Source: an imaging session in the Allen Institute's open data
# A motor cortex neuron that does its best work after it has been paid

For eighteen minutes, one neuron in a mouse's motor cortex controlled a water spout. The more active the cell, the faster the spout slid towards the mouth. The obvious expectation is that such a cell comes to fire hardest just before the water arrives. This one was most active 1.1 seconds afterwards, when the spout had stopped and its activity could earn nothing. While it was in control, it did no better than it would have done at rest.

The mouse still earned water on 77 of 95 trials, and the surrounding circuit was far from idle. Neighbouring cells followed the spout's approach, became active in a repeatable order as licking began, and changed state when water came. The session shows a cortex that tracks a task closely without any clear sign of having learned to drive it.

## The circuit and the experiment

The cells lay 150 micrometres deep in primary motor cortex, a depth that corresponds to upper layer 2/3. This layer sits between sensation and action. In the mouse forelimb pathway, it receives excitation from somatosensory cortex and passes excitation to the neurons that project to the spinal cord (Yamawaki and colleagues, eLife, 2021). It can also change quickly. In a published version of this task, mice raised the activity of a single "conditioned neuron" within tens of trials, while most of its neighbours changed little (Daie and colleagues, bioRxiv, 2026).

Here, a head-fixed, four-month-old female sat in a tube while a microscope measured calcium signals, a proxy for firing, from 22 hand-picked cells 58 times a second. One was the conditioned neuron. The other 21 are called its neighbours, although their distances from it are unknown. The records do not say which class of neuron carried the calcium indicator. Water restriction had begun a week earlier, so the mouse was probably early in training.

Each trial opened with a tone and with the spout 7 mm from its final position, a distance called the gap below. The conditioned neuron had ten seconds to close the gap. If it succeeded, a lick released water. Either way, the spout then stayed where it was for at least three seconds. After 13 trials the gain was halved, so the same journey needed twice the activity.

Activity is given as percent brightness above each cell's own baseline, and changes are given in percentage points. The microscope lost track of the cells for 15% of the session, mostly in the second half, and those moments are left out (grey bars in the first figure). All measurements come from this one session in one mouse.

## 1. The conditioned neuron bursts a second after water

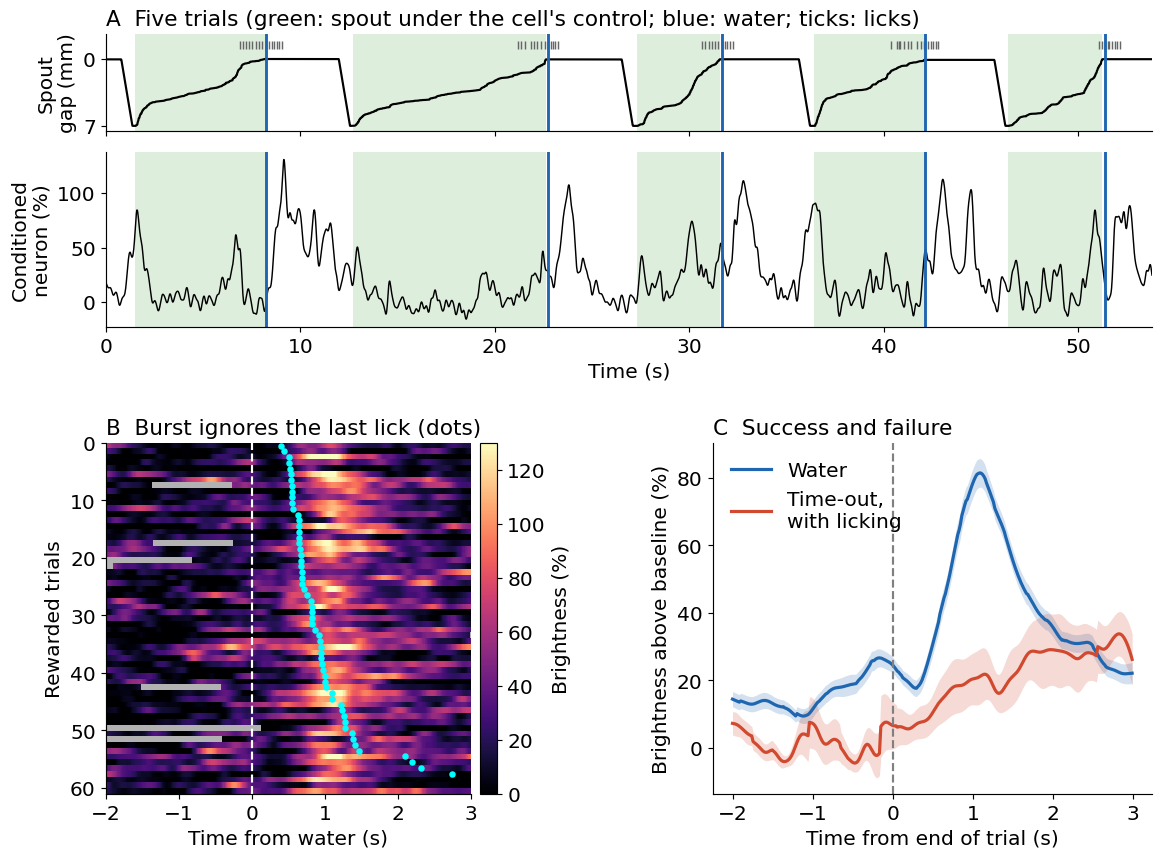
When water arrived, the conditioned neuron at first did little. About half a second later it began to climb, peaked at 82% above baseline at 1.1 seconds, and stayed above half height for about 0.8 seconds. Over the second surrounding that peak it averaged 66%, against 18% while it was bringing the spout in. The burst exceeded the working level on 64 of 66 measurable rewarded trials. Had it counted, the activity in the three seconds after water would have moved the spout 1.2 times the full distance, even at the lower gain.

The mouse usually stopped licking at about this time, so the cell might simply mark the end of a lick bout. Its timing says otherwise. In trials where the last lick came early, midway or late (typically 0.55, 0.83 and 1.38 seconds after water), the burst peaked at 1.08, 1.03 and 1.12 seconds. On 12 failed trials in which the mouse licked a dry spout, the cell reached only 19% at the same delay after the time-out. Large events were not exclusive to water, however: several failures were followed by sizeable, irregularly timed ones.

Brain movement is too small to explain the burst. Licking shifted the tissue by about 2 micrometres, enough to change this cell's brightness by roughly five points, and the burst still averaged 56% on 14 trials with little measured shift. Nor was it a glow across the whole field, since the other 21 cells dimmed by three points on average.

The burst followed the very first earned reward, so this session did not create it, although it swelled from just under 60% in the first 13 trials to about 80% in trials 22 to 44 before easing back. It also differs from the published pattern, in which the conditioned neuron's gain in activity after reward was attributed to activity lingering from the end of the trial. Here the burst is a separate event.

Its cause is a guess. The long, fixed delay would suit an input tied to a stage of drinking, such as swallowing or resetting the jaw. A reinforcement signal is also possible. Reward recruits VIP interneurons, which inhibit other inhibitory cells, across the cortex (Szadai and colleagues, eLife, 2022), and several cell classes in motor cortex respond to it (Lee and colleagues, eLife, 2022). Water, the click of the valve and drinking always came together here, so they cannot be told apart.

## 2. The cell's resting activity would have done the job as well

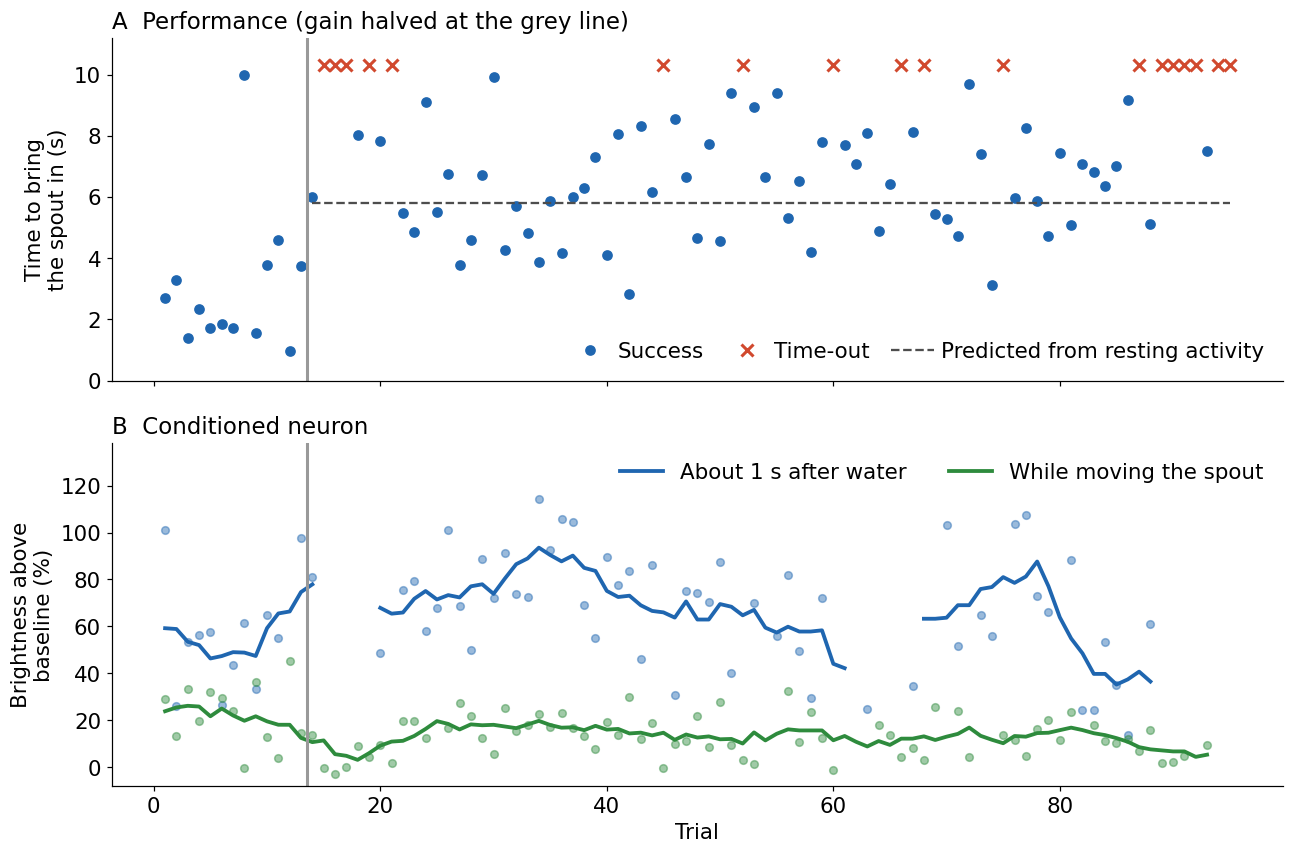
At the original gain, the neuron succeeded on all 13 trials, in a median of 2.3 seconds. After the gain was halved, it failed five of the seven trials from 15 to 21. It then succeeded 23 times in a row. On its own, that run looks like learning.

The cell's activity suggests a more modest story. Its working level was 23% during the easy trials, sank to 3% during the failures and came back to 18% during the run of successes. It recovered lost ground but did not pass its starting level. In the last nine trials it sank again, to 7%, and only two succeeded, although poor tracking of the cells clouds that final stretch. The recovery was not unique to the conditioned neuron either. It gained 15 points and the typical neighbour gained three, but two neighbours gained 24 and 28.

The plainest benchmark is the activity the same cell produced during about 100 seconds of rest before the task. Fed through the harder rule, that activity would have succeeded every time, in a median of 4.5 seconds. Allowing for the slight dimming of the cell between rest and task, it would have succeeded about 90% of the time, in about 6 seconds. The real mouse succeeded on 64 of 82 harder trials, or 78%, and the median trial lasted 7.1 seconds. That shortfall lay in trials during which the microscope lost the cell. On the 53 well-tracked trials she succeeded 89% of the time, in 6.5 seconds, much as rest predicts.

Rest was enough because the threshold for moving the spout lay only 7% above the cell's baseline. Small fluctuations crossed it constantly, and about a third of the drive came from rapid flicker that is mostly measurement noise. Noise on a flat baseline would have needed 16 seconds or more, so real activity was still required.

One plausible reason for the lack of improvement is that an easily met rule gives the circuit little to learn from. Another is that the cell's strongest input arrives after reward, too late to be reinforced by it. A large burst did not reliably predict a faster next trial. The rest sample is short, and the comparison cannot exclude learning on earlier days.

## 3. Activity at the start of the trial gives the spout its first push

The conditioned neuron had a second, smaller event. It averaged 27% around the tone and peaked about 0.2 seconds after it, before falling to 10% between 1.5 and 3 seconds into the trial.

The event's beginning is harder to place. About 0.7 seconds before each tone, the spout withdrew to its starting point, and after a success the cell climbed during this withdrawal. But after a success the apparatus also waited for the cell to go quiet before withdrawing, which can manufacture an apparent rebound. No such wait followed a failure. The cell was then just as high around the tone, at 31% against 3% later, yet it had not risen during the withdrawal. It stood at 24% beforehand and 20% while the spout moved, and peaked only half a second after the tone.

Because control began at the tone, this activity did useful work. On successful harder trials, the first second supplied a median 21% of the journey and the last second 16%, which is what an even pace would give. In the published task, where neurons were chosen for having little response at the start of the trial, most of the travel came in the final second. This neuron tended to give a modest early shove and then move the spout in fits and starts. The source could be the tone, the withdrawing spout or the mouse's reaction to either, since one always followed the other.

## 4. Water sends the neuron and a partner opposite ways, but their link survives

Two neighbours brightened when the spout moved quickly. They might have been sensing its motion, but they had another reason to do so: they tended to be active together with the cell that moved it. Their correlations with the conditioned neuron were 0.28 and 0.29 during the approach. They were 0.33 and 0.32 between trials, with the spout still, and 0.32 and 0.35 at rest before the task. The partnership was already there, and putting the spout under the neuron's control did not strengthen it.

Water pulled their average levels apart. As the conditioned neuron rose by 43 points from its level just before reward, the first partner fell by 24 points and the second barely changed. The first partner fell on 92% of measurable rewarded trials, about 0.2 seconds ahead of the burst.

Around those different averages, the cells went on fluctuating together, with correlations of 0.26 and 0.25 during the burst. Larger bursts went with smaller falls in the first partner, the opposite of what would be expected if the burst were suppressing it.

The simplest reading is that the conditioned neuron has at least two sources of drive that add together. One is shared with its partners, fluctuates whether or not there is a task, and helps move the spout. The other arrives after water and favours this cell while the first partner is inhibited or loses an input. That wiring is an inference, and stray light from surrounding nerve fibres could contribute to the correlations. Stray light could not easily drive the two cells in opposite directions.

## 5. Two cells trade places as the spout comes closer

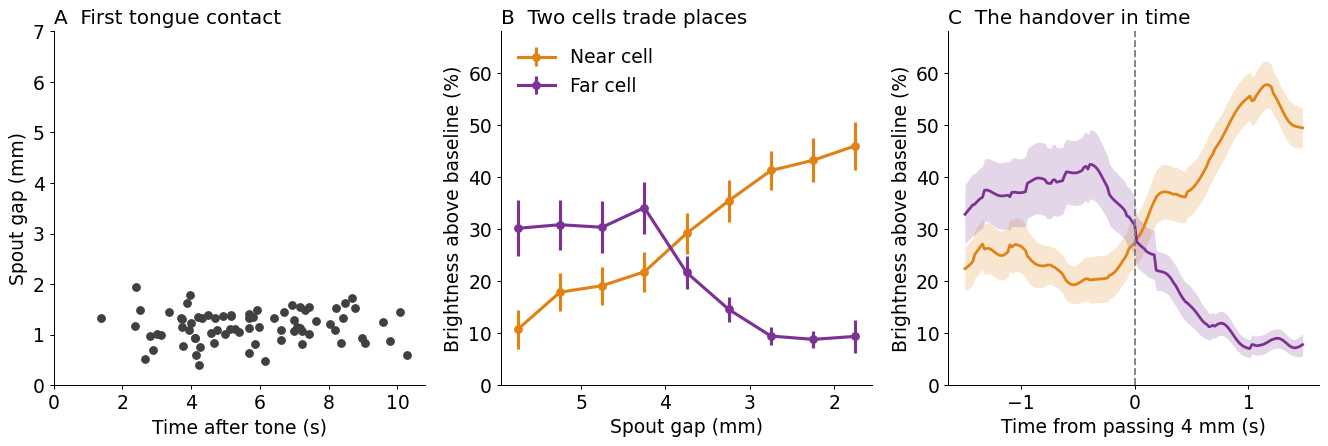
The tongue first touched the spout at a gap of about 1.1 mm, whether that point came three or nine seconds after the tone. This distance probably reflects the tongue's reach. The small brain shift that accompanies licking appeared only at first contact, which suggests that the mouse had been waiting and not licking the air.

Two cells registered the approach well before then. Once the trial was under way, a "far cell" averaged 30% when the gap was 4 to 6 mm and 10% when it was 1.5 to 3.5 mm, falling on 50 of 64 trials. A "near cell" did the reverse, rising from about 19% to 43%, and rose on 51 of the 64. Their curves crossed at about 4 mm, a point the spout passed a median 2.7 seconds before the first lick on the harder trials. The far cell's decline was the more abrupt, and was largely complete within a second.

Both patterns held in each half of the session and exceeded what mismatched spout journeys produced by chance. The brain's sideways position was nearly the same at the two distances. On held-out trials, distance explained 12% and 9% of the variation in the near and far cells, whereas elapsed time explained 7% and 3%.

These are not pure distance meters. Distance added at most one or two points once time, recent spout speed and brain movement were all taken into account. The far cell was also fairly quiet in the first second, when the spout was farthest, and became active again during licking. A reasonable guess is that the spout assembly reaches the whiskers at around 4 mm, or that the mouse changes posture there. The published apparatus carried a pole for just such whisker feedback. Either way, activity in this layer reflected the spout's progress seconds before the first lick.

## 6. Cells join the lick bout in a repeatable order

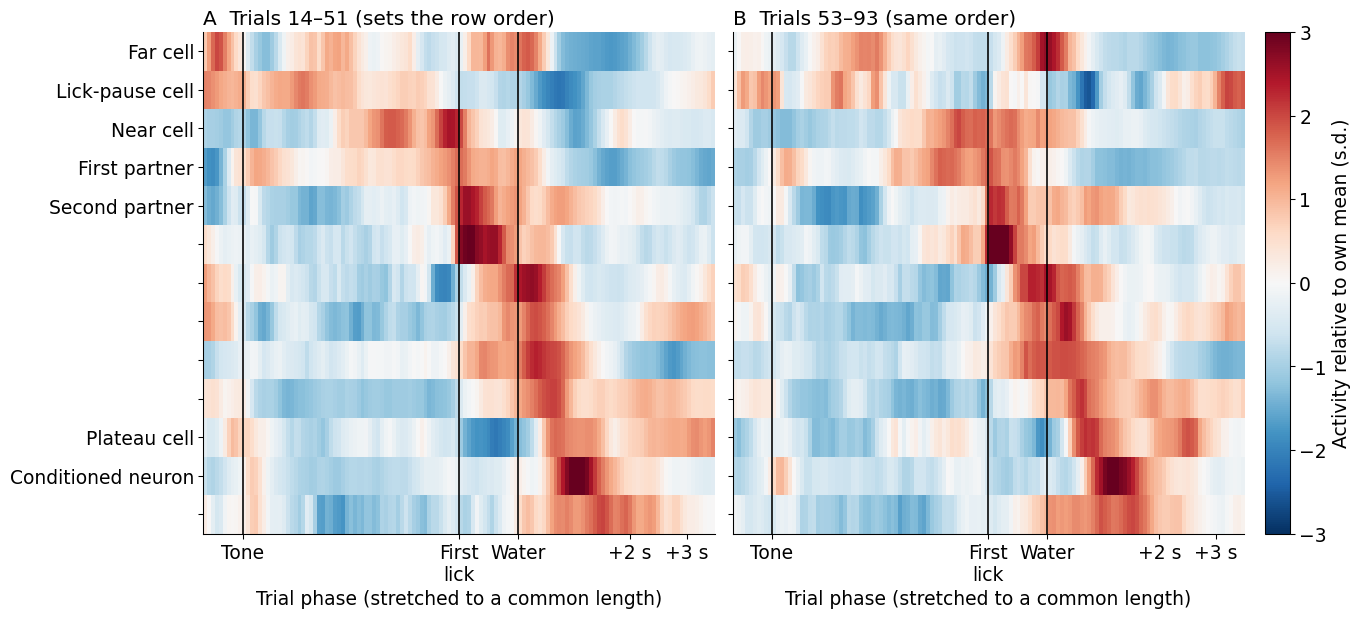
Thirteen of the 22 cells followed the task clearly, meaning that task events predicted more than 5% of their variation on held-out trials. The figure ranks them by when they peaked. Their median was 14%, and the conditioned neuron led with 32%. In all thirteen, the task explained activity that measured brain movement did not. Several of the other nine mainly reflected movement.

Seven cells came on with the first lick. The second partner and one other cell reached half of their rise 0.15 and 0.12 seconds before tongue contact. Two more reached half height at contact, and three did so 0.2 to 0.45 seconds later. Their order was similar in early and late trials, with a rank correlation of 0.82, and they stayed active into the bout.

The near cell and the first partner rose earlier, about 0.7 and 0.26 seconds before contact, but that is not evidence that they prepare the lick. They rose almost as much when the spout passed 3 mm and no lick followed: by 11 and 8 points, against 15 and 11 at the first lick. The spout tends to come within reach during a push from the conditioned neuron, so cells that follow that neuron or the spout will seem to anticipate licking. The near cell dropped back as soon as licking began.

The tongue must start moving before it touches anything, so leads of a tenth of a second could belong to the movement itself. The sequence probably mirrors successive stages of the behaviour, along with differences in how fast each cell's calcium builds up. It does not show that each cell excites the next.

Cells largely kept their parts. Their profiles across the trial correlated at a median of 0.88 between the early and late halves, about as high as the 0.85 between alternate trials. All thirteen resembled their own earlier profile more than that of any other cell. Strength was less fixed: the far cell's swing doubled, and its highest peak moved to the licking period. Another cell's swing fell by more than half, although its baseline also dimmed by a tenth, so slipping focus may have contributed.

## 7. Water ends the licking, and failure leaves the circuit running

The mouse licked longer when she got nothing. Between 1.5 and 3 seconds after water, she made only 0.4 licks per second. On failures in which the spout had come within reach, she was still making 3.1.

The circuit showed the same asymmetry. In the three seconds after the outcome, ten cells were more active following failure and only two following water. The near cell, for example, held 42% after failure and 19% after water. The two that favoured water were the conditioned neuron and a "plateau cell". The plateau cell was suppressed during dry licking, stepped up by 22 points about 0.36 seconds after water, and held that level for at least three seconds.

Water redistributed activity more than it silenced it: compared with the second before, nine cells dimmed and seven brightened. The response had an order, with the plateau first, then a decline in the approach cells at about 0.5 to 0.6 seconds, then the burst.

It would be tempting to call the ten that favoured failure error cells. Eight still differed after allowing for lick rate and brain movement, but two of those eight were traces dominated by movement, so the allowance is evidently incomplete. With only 12 such failures, continued effort towards a spout that is still there is the more economical explanation.

One apparent memory signal shows the danger. A cell stood at 35% just before the next tone if the previous trial had been rewarded, and at 14% if it had not. Yet two to three seconds after the last lick, this "lick-pause cell" reached much the same level whether the bout had been rewarded (31%) or dry (34%), although after dry bouts the next trial had usually begun by then. It probably just recovers whenever licking stops, and licking stopped sooner after water.

## What the session adds

In this patch of layer 2/3, cells divided a simple act into stages: spout far, spout near, tongue out, water received. The conditioned neuron belonged chiefly to the last stage, and the apparatus was asking it to work during the first two. It got by on activity at the start of the trial and on ongoing fluctuations of the kind it shared with its neighbours at rest.

Whether a neuron's existing place in such a sequence limits how readily it can be conditioned is a question that one cell cannot settle. Face movements and arousal were not measured in this account, and they could underlie several of the signals. What the session does show is that a high success rate, and even a recovery from failure, can occur without the controlling neuron outperforming its own resting activity.

